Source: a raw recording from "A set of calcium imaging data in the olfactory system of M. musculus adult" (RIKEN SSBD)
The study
In vivo two-photon GCaMP imaging of the adult mouse olfactory system, from sensory neurons to mitral/tufted cells, comparing activity during nasal airflow (natural breathing, artificial sniffing or continuous flow) and during odors at several dilutions.

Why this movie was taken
It is one odor trial of many, not chosen for what it shows. A living, tracheotomized mouse receives octylamine 1:100 (inferred from the label) for 12 s, with artificial sniffing at one cycle per 0.6 s (inferred). GCaMP3 reports calcium in mitral/tufted cells, probably dendrites in glomeruli (inferred). Both panels show the same 334 x 24 µm strip: top, gray fluorescence; bottom, dF/F against the 48-53 s mean (black no change, red +30%, yellow +80%, white +150% or more, blue -25%, cyan -50%). There are 282 frames, 0.099 s apart, each the mean of 3 scans, covering 48.0-75.8 s of an 81 s recording. Stimulus times were not recorded; onset near 55 s is inferred from sampled trials of the series. Blur limits fine detail, detector offset is not subtracted, and motion and bleaching are uncorrected.

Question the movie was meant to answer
Does calcium in these mitral/tufted structures change around the odor exposure, and if so where, when and in what direction?

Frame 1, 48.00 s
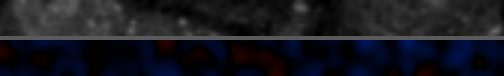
Mitral and tufted cells are the output neurons of the olfactory bulb. Each typically sends one apical dendrite into a single glomerulus, where its tuft receives glutamate from the axons of sensory neurons that share one odorant receptor. Periglomerular and other local interneurons trim that input by inhibition, so an odor can raise or lower calcium in different glomeruli. GCaMP3 brightens as calcium enters through voltage-gated channels and NMDA receptors, and it lags firing by roughly hundreds of milliseconds. Because the tracheotomy separates breathing from nasal airflow, the artificial sniff sets when air, and soon octylamine, an amine, reaches the nose. Airflow alone can also drive sensory neurons, some of which are mechanosensitive in other work.

Here the labelled neuropil forms a brighter rounded territory at one end of the strip and a broad, dimmer one toward the other, probably two glomeruli. A smaller dim lobe borders the brighter territory and is about as well labelled as the dimmer one, so it may be the edge of a third glomerulus; the rest of the tissue between is dark and sparsely labelled. The few bright spots may be dendrites in cross-section or small somata. The cells appear to be at pre-odor baseline: dF/F shows only weak, patchy rises and dips that ignore these territories, as expected from noise and ongoing activity. One frame cannot show whether sniffing already paces calcium.

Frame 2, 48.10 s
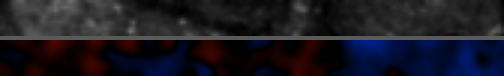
The mitral/tufted tufts of the dimmer, broader territory, the probable second glomerulus, may be dipping together: dF/F there is now mildly below the pre-odor mean across most of its width, where a moment ago the dips were scattered. The brighter territory and the tissue between stay a patchwork of weak rises and dips. This tempers my earlier remark that the fluctuations ignore the territories, though one 0.1 s step is still within what noise could produce.

If the dip is real, a shared cause is likely, because tufts in one glomerulus receive common sensory input and local inhibition. One guess is the trough between artificial sniffs: the reference averages over several cycles, so calcium falling between airflow-driven inputs would read as negative without any active suppression. Slight tissue movement out of the focal plane could look the same. Recurrence about every 0.6 s would favour sniff pacing, although motion could follow that rhythm too. It is well before the inferred odor onset, so octylamine is an unlikely cause.

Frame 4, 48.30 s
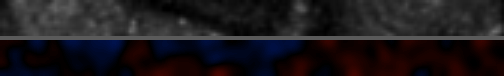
The tufts of the dimmer territory swing together from a shared dip to a weak shared rise. Calcium signal stays mildly below the pre-odor mean at 48.20 s, then within one 0.1 s step sits slightly above it across nearly the whole territory. Persistence followed by a coordinated reversal makes independent pixel noise a poorer explanation than I allowed earlier. A fresh sniff-driven burst of sensory input, depolarizing sister tufts in one glomerulus, would probably produce this: calcium entry lifts GCaMP3 quickly, and its slower decay would make the trough.

The brighter territory does not follow; it is patchy, with modest dips. Different airflow sensitivity or sniff phase could explain that, but so could motion. The bright spots hold their places, arguing against a large sideways shift, yet a faint curved texture appears in the dimmer territory and the rise spills into the neighbouring sparse tissue, so movement remains possible. One half-swing cannot establish a 0.6 s rhythm.

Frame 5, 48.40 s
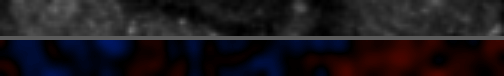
The mitral/tufted tufts of the dimmer territory probably hold raised calcium for a second 0.1 s step. The weak rise persists, is slightly stronger and more even, and still lies far below +30%. Its edge now follows the territory more closely, with part of the bordering sparse tissue back at or below baseline. The curved texture has faded while the rise remains, so the rise does not depend on it, which modestly weakens the motion explanation. A focal shift is still possible.

A rise that builds over a couple of frames suits a small burst of calcium entry reported by slow GCaMP3, probably from airflow-driven sensory input shared by sister tufts.

The brighter territory does not join in. Its weak dips have spread and shifted, but by no more than the frame-to-frame flicker, so lateral inhibition between the two glomeruli would be a guess. A fall back toward the trough over the next few frames would support sniff pacing.

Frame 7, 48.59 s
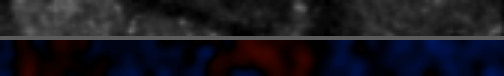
The mitral/tufted tufts of the dimmer territory lose their weak shared rise within about 0.2 s. Calcium signal there breaks into patches around the pre-odor mean at 48.49 s, then sits mildly below it across nearly the whole territory. This is the return to a trough that sniff pacing predicted: the rise lasted about 0.25-0.3 s, close to half of a 0.6 s sniff, although one loose cycle cannot establish the rhythm.

The fall is about as quick as the rise, which is unusual for slow GCaMP3 but possible for a swing of only about 5% either way, where each sniff needs to change calcium very little. Movement is the other explanation. A tracheotomized mouse still breathes through its trachea, so breathing could shift the tissue, but at a rhythm that need not match the artificial sniff.

The brighter territory stays patchy. Sparse tissue beside the dimmer territory now reads weakly positive, but its patches shift every frame and its low baseline exaggerates noise, so it is not clear activity.

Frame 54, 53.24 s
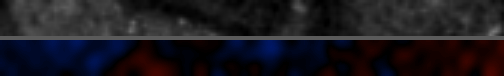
The mitral/tufted neuropil is still at pre-odor baseline after nearly five more seconds of sniffing: both probable glomeruli keep their resting GCaMP3 brightness and stay well below +30%. No octylamine response has begun, though near-zero averages are partly built in because the reference runs to 53 s.

Underneath is a repeating swing of about 5% either way. The dimmer territory's calcium signal was weakly raised near 52.65 s, dipped by about 52.95 s and is raised again now, and across the baseline these swings recur every 0.6 s. That matches the artificial sniff.

The brighter territory takes part after all, correcting my view that it is only patchy: it dips when the other rises and recovers toward baseline between. The bright process in the sparse tissue swings with the brighter territory, while the dim lobe beside it follows another phase. Airflow input arriving at a different phase in each glomerulus, or inhibition through local interneurons, could produce such opposition; in other work patterned airflow without odor drives sensory axons in about half of glomeruli (PMC13116878). Sniff-locked tissue movement is now less likely, because each territory swings as a unit, the sparse tissue between hardly swings, and the tissue shows almost no sideways shift with the sniff. A tiny shift in depth cannot be excluded.

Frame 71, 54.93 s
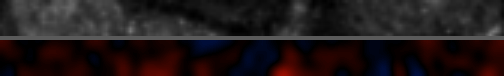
The mitral/tufted neuropil is still cycling around its pre-odor baseline, with no clear octylamine response yet, although the inferred onset is close. The dimmer territory's calcium signal is weakly raised at 54.3-54.4 s, falls to a shared dip by 54.6-54.7 s, then recovers, with patches back above the mean now. That swing again fits a cycle of about 0.6 s, so the artificial sniff remains the best guess for its pacing.

The brighter territory overlaps with it briefly, still low at 54.63 s as the dimmer one dips, then returns toward baseline sooner and is now weakly raised. Averaged over the whole baseline, however, the two remain close to opposite, about half a cycle or 0.3 s apart. Different airflow latency in each glomerulus, or local inhibition, could hold them there.

The present rise spans both territories and much of the sparse tissue. It could be the first odor-driven input, but it is no larger than earlier swings. The strongest spot, beside the bright process in sparse tissue, appears only in this latest frame over a low baseline. A rise outlasting the next trough would distinguish odor from sniff.

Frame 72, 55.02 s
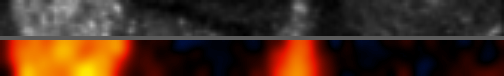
The mitral/tufted tufts of the brighter territory switch on: calcium jumps from near baseline to roughly +50-80% within one 0.1 s step. The timing matches the inferred octylamine onset, so this is probably the first odor-laden sniff. Glutamate from sensory axons would depolarize sister tufts together, opening NMDA receptors and voltage-gated calcium channels; so fast a rise in GCaMP3 suggests synchronous firing.

The rise fills the territory and stops sharply at its margin, as expected if one glomerulus shares one input, and many small tuft branches inside it brighten. The bright process in the sparse tissue rises too, by about half, and may be a dendrite or a slice of another responsive glomerulus. The dimmer territory stays near its mean, so its receptor is probably less sensitive to octylamine. That selectivity, at this size, argues against movement.

The spot beside the process that I discounted at 54.93 s may have been the earliest sign of this response.

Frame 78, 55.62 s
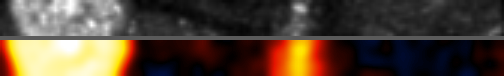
The mitral/tufted tufts of the brighter territory complete one large calcium transient, probably driven by the first octylamine-laden sniff. Signal passes +150% within about 0.2 s, stays at the top of the scale until 55.42 s, hiding the true peak, then eases to roughly +120-150%. The bright process peaks near +120% at 55.22-55.32 s and falls to about +75%. Fast entry and slower loss fit a brief synchronous burst, followed by calcium clearance and GCaMP3 unbinding. Both responses outlast the next trough, so they are not ordinary sniff swings. They share timing, but the process could be a dendrite or a slice of another glomerulus.

The dimmer territory dips from about 55.12 s, to about -7% at 55.32-55.42 s, and is mostly recovering by 55.62 s. It was due a trough then, and this one is no deeper than those before odor, so sniff pacing may suffice for it. What differs is the crest: by 55.62 s calcium has only regained about -1%, where earlier crests reached roughly +4 to +7%. Local interneurons may therefore be adding lateral inhibition, though one weak crest is thin evidence; a dip persisting through later sniffs would favour that.

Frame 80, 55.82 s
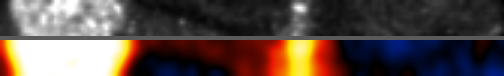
The mitral/tufted tufts of the brighter territory take in a second burst of calcium, probably from the next octylamine-laden sniff. Signal climbs from roughly +100-150% in patches at 55.72 s and passes the top of the scale almost throughout by 55.82 s, about 0.7 s after the first rise began. This burst lands before the first transient has cleared, so slow GCaMP3 decay lets the two sum. The clipped scale hides whether this peak exceeds the first. The bright process climbs with it, from about +80% to above +100%, so both probably follow the same sniff-timed input.

The dimmer territory, almost recovered, sinks into a shallow dip again as the others rise. That repeat fits lateral inhibition through local interneurons slightly better than before, but its usual sniff trough or movement could still explain it.

Sparse tissue beside the process turns weakly positive, perhaps from weak neuropil activity, or from scattered light over a low baseline.

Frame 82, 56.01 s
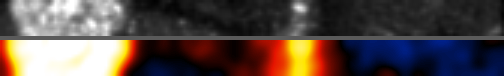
The mitral/tufted tufts of the brighter territory pass the crest of their second octylamine burst. Calcium signal tops the scale throughout at 55.91 s, and by 56.01 s a few central patches slip just below it, so entry has probably slowed enough for clearance and GCaMP3 unbinding to begin to win. The bright process stays near +100%, easing slightly, which keeps it in step.

The dimmer territory's dip meanwhile spreads and becomes more even, though it stays shallower than -25%. It comes about 0.6 s after the previous low, so the loss repeats with each sniff. Periglomerular or other interneurons driven by the active glomerulus could suppress these tufts, cutting their resting calcium entry. Since pre-odor troughs kept a similar rhythm, airflow pacing or tissue movement still explains the timing; a dip that fails to recover before the next sniff would favour inhibition.

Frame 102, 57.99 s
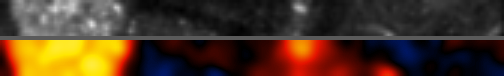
The mitral/tufted tufts of the brighter territory still fire with each sniff, but the octylamine response has weakened within about 2 s. Their calcium signal now swings from roughly +75-95% at 57.40 s to +105-140% at 57.70 s and back by 57.99 s, keeping the 0.6 s cycle. Even the new crest is below the earlier one, which topped the scale. The bright process weakens too, cycling between about +55% and +95% at its core in step. Sensory neuron adaptation, or interneurons curbing glutamate release from sensory axons, could explain this; the movie cannot separate them. Calcium never clears between sniffs, so a raised floor remains.

The dimmer territory dips as a whole at the others' crest, to about -7%, and climbs only to about -1% by 57.99 s. Since the odor response began its average over a sniff cycle has sat near -4%, where before odor it stayed within about 2% of the mean, and the repeat octylamine trials of this field show the same early loss. That favours odor-driven suppression, probably lateral inhibition by local interneurons, laid over the sniff swing. The dim lobe beside the active tufts has also fallen, to about -5%.

A small spot at the dimmer territory's margin, along the curved texture, has climbed steadily since about 56 s to roughly +25-30%: perhaps an active dendrite, or one shifting into focus.

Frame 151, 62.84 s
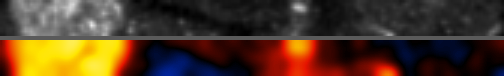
The mitral/tufted tufts of the brighter territory have settled into a sustained, sniff-paced response about 8 s after the inferred octylamine onset. Their calcium signal climbs from roughly +70-100% at 62.25 s to about +105-140% at 62.44-62.54 s, then falls back by 62.74 s. This is little different from 57.4-58.0 s, so the early decline levelled off. Sensory adaptation or presynaptic inhibition may have reached a balance with the input renewed by each sniff. The bright process still keeps step, swinging between about +55% and +85% at its core.

The dimmer territory dips around the others' crest and climbs a few percent above baseline by 62.74 s. Its average over a sniff cycle has returned to the pre-odor level since about 58.5 s, so its suppression was transient, lasting some 3 s; the sniff swing that remains is about half its pre-odor size. The dim lobe beside the active tufts instead stays near -4 to -5%, which suggests more lasting surround inhibition, although bleaching or drift could still mimic so small a loss.

The small spot along the curved texture has risen to about +40% or a little more, with little sniff modulation. The same place brightens over several seconds in repeat octylamine trials, clearly in two of three, so slow odor-driven activity in a dendrite is a better guess than a chance focal drift.

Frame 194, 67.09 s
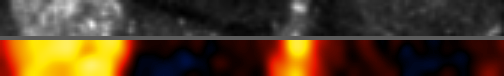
The brighter territory's mitral/tufted tufts hold their sniff-paced octylamine response for roughly 12 s after the inferred onset. Calcium crests at about +90-130% at 66.70 s, sinks to roughly +60-90% by 67.00 s and is turning up again by 67.09 s, only slightly below the range near 62.5 s. Renewed input on each sniff therefore still appears nearly to balance adaptation and inhibition, and no odor offset is visible yet.

The bright process has strengthened instead, now swinging between about +70% and +115% at its core, with more of its length lit. It keeps the sniff rhythm, so its input may have grown or adapted less. Repeat trials do not show this late growth consistently, so slow focal drift could also expose more of it.

The spot along the curved texture has faded to roughly +5-10% throughout the cycle. It fades before the expected odor offset in the repeat trials where it was strong too, so its dendrite probably carries a slow response that adapts, rather than one locked to each sniff. The dimmer territory dips near the others' crest and recovers, so sustained suppression there remains unsupported. The dim lobe beside the active tufts is still slightly negative, though less evenly.

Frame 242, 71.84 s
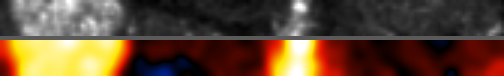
The mitral/tufted cells appear to respond to the end of the odor, switching to a new state from about 67.3 s, some 12 s after the first rise. The dimmer territory, barely affected so far, rises across its whole width from about +3% to +16% between 67.19 and 67.49 s. It then swings with the sniff around roughly +10 to +13%, between about +3% and +18%, still raised on average at 71.84 s. A small bright structure at its far edge rises with it, reaching about +40% on crests. Repeat octylamine trials show the same rise 12-13 s after onset, which argues against drift. An offset response is rare but known: about 2% of responding glomerular regions rose at odor offset in other work (PMC3578271). Release from inhibition, or input from receptors that respond as the odor thins, could explain it.

The brighter territory stays active but nearly loses its rhythm. Its swing shrinks from about 20% either way to about 3-5%, while the mean climbs from near +95% to about +120% at 69-71 s, easing to +95-130% by 71.84 s. Because the dimmer territory still follows the sniff, airflow has probably not stopped. Octylamine lingering in nasal mucus or persistent bulb activity could keep the calcium high; GCaMP3 decay alone should have lowered it by now.

The bright process strengthens from 67-68 s until its core nears or tops +150%, so clipping may hide modulation there. It does so in the repeat trials as well, making drift an unlikely cause. The dim lobe beside the brighter territory returns to baseline, as if its inhibition had lifted.

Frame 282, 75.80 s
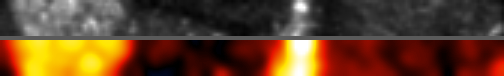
The brighter territory's mitral/tufted tufts are finally losing calcium, but slowly. Signal eases from about +95-130% near 71.8 s to +75-100% at 75.21 s and roughly +65-90% by 75.50-75.80 s, with no clear sniff crest. A decline over seconds, slower than GCaMP3 decay, fits waning residual octylamine or fading after-discharge in the bulb. One small patch inside stays brighter, so some dendrites may retain more activity.

The bright process still holds its core close to or above +150%. This divergence suggests separate input, perhaps another glomerulus; the repeat octylamine trials diverge in the same way, so focal drift is a poor explanation.

The dimmer territory still swings with the sniff, falling from about +10% to +4% by 75.60 s and rising again by 75.80 s. Its offset rise has faded only slightly, and the continuing rhythm makes halted sniffing unlikely.

Overall, the movie shows large, selective calcium increases from about 55 s that outlast the expected odor period, a brief early suppression of the dimmer territory, and a second change near 67.3 s that probably marks odor offset.

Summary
Mitral and tufted cells carry odor signals out of the olfactory bulb. Their dendritic tufts receive glutamate in glomeruli, and local interneurons limit that input. From 48 to about 54.9 s, calcium swung by only about 3-5% around baseline at 0.6 s, probably from airflow-driven input, with the brighter and dimmer territories in nearly opposite phase. At about 55.0 s, calcium in the brighter territory jumped, passing +150% within about 0.2 s, and the bright process rose with it. A second burst followed at 55.8 s. By 57-58 s the response had weakened to a raised floor with 0.6 s crests, probably as adaptation and presynaptic inhibition balanced renewed input. The dimmer territory meanwhile averaged about -4% over each sniff cycle until about 58 s, then returned to baseline; a dim lobe beside the active tufts stayed near -4% through most of the odor.

Near 67.3 s, about 12 s after onset, the system switched state. The dimmer territory rose within about 0.3 s to roughly +16% and stayed near +10%, still swinging with the sniff. The brighter territory nearly lost its rhythm, climbed to a plateau near +120% at 69-71 s and then declined to about +75%. The process grew until its core was close to or above +150% and stayed there to the end.

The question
The movie answers it largely. Calcium increases in the brighter territory and bright process from about 55.0 s (55.02, 55.62 and 55.82 s), cycles with sniffing (57.99 s), and remains high at 75.80 s. It falls slightly in the dimmer territory for the first 3 s of odor, then rises there from about 67.3 s. Sharp territorial limits make movement a poor explanation. Three repeat octylamine trials of this field show the same onset, early dip and late rise. The link to octylamine still rests on inferred timing, without a no-odor control. The early dip is small and rides on troughs already present before odor (48.59 s), so its cause, probably lateral inhibition, is unproven. Clipping hides the true peaks, and the movie ends before recovery.

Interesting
1. The dimmer territory barely responds during odor but switches on near 67.3 s, as the brighter territory loses its rhythm. The repeat trials show it 12-13 s after onset, so this is probably an odor-offset response, a rare type in other work (PMC3578271). Release from inhibition, thinning odor or changed airflow could each cause it. I am confident of the change, not its cause. Vary odor duration and dilution, log valve and airflow signals, and image sensory axon terminals in the same glomerulus.

2. The bright process strengthens after 67 s while the brighter territory later weakens. All four trials share this, so focal drift is unlikely; it may belong to another glomerulus whose input persists. Confidence is moderate. Take z-stacks to identify it, add a calcium-insensitive red marker, and compare odor dilutions.

3. Before odor, the territories swing about half a sniff cycle apart, each as a unit, while the sparse tissue between hardly swings. The repeat trials keep this relation, which may reflect different airflow latency or local inhibition; clean-air inhalation alone can suppress some of these cells in other work (PMC6597857). Confidence is high for the rhythm, moderate against movement, and low for the mechanism. Stop nasal airflow while tracheal breathing continues, then block GABA receptors locally.

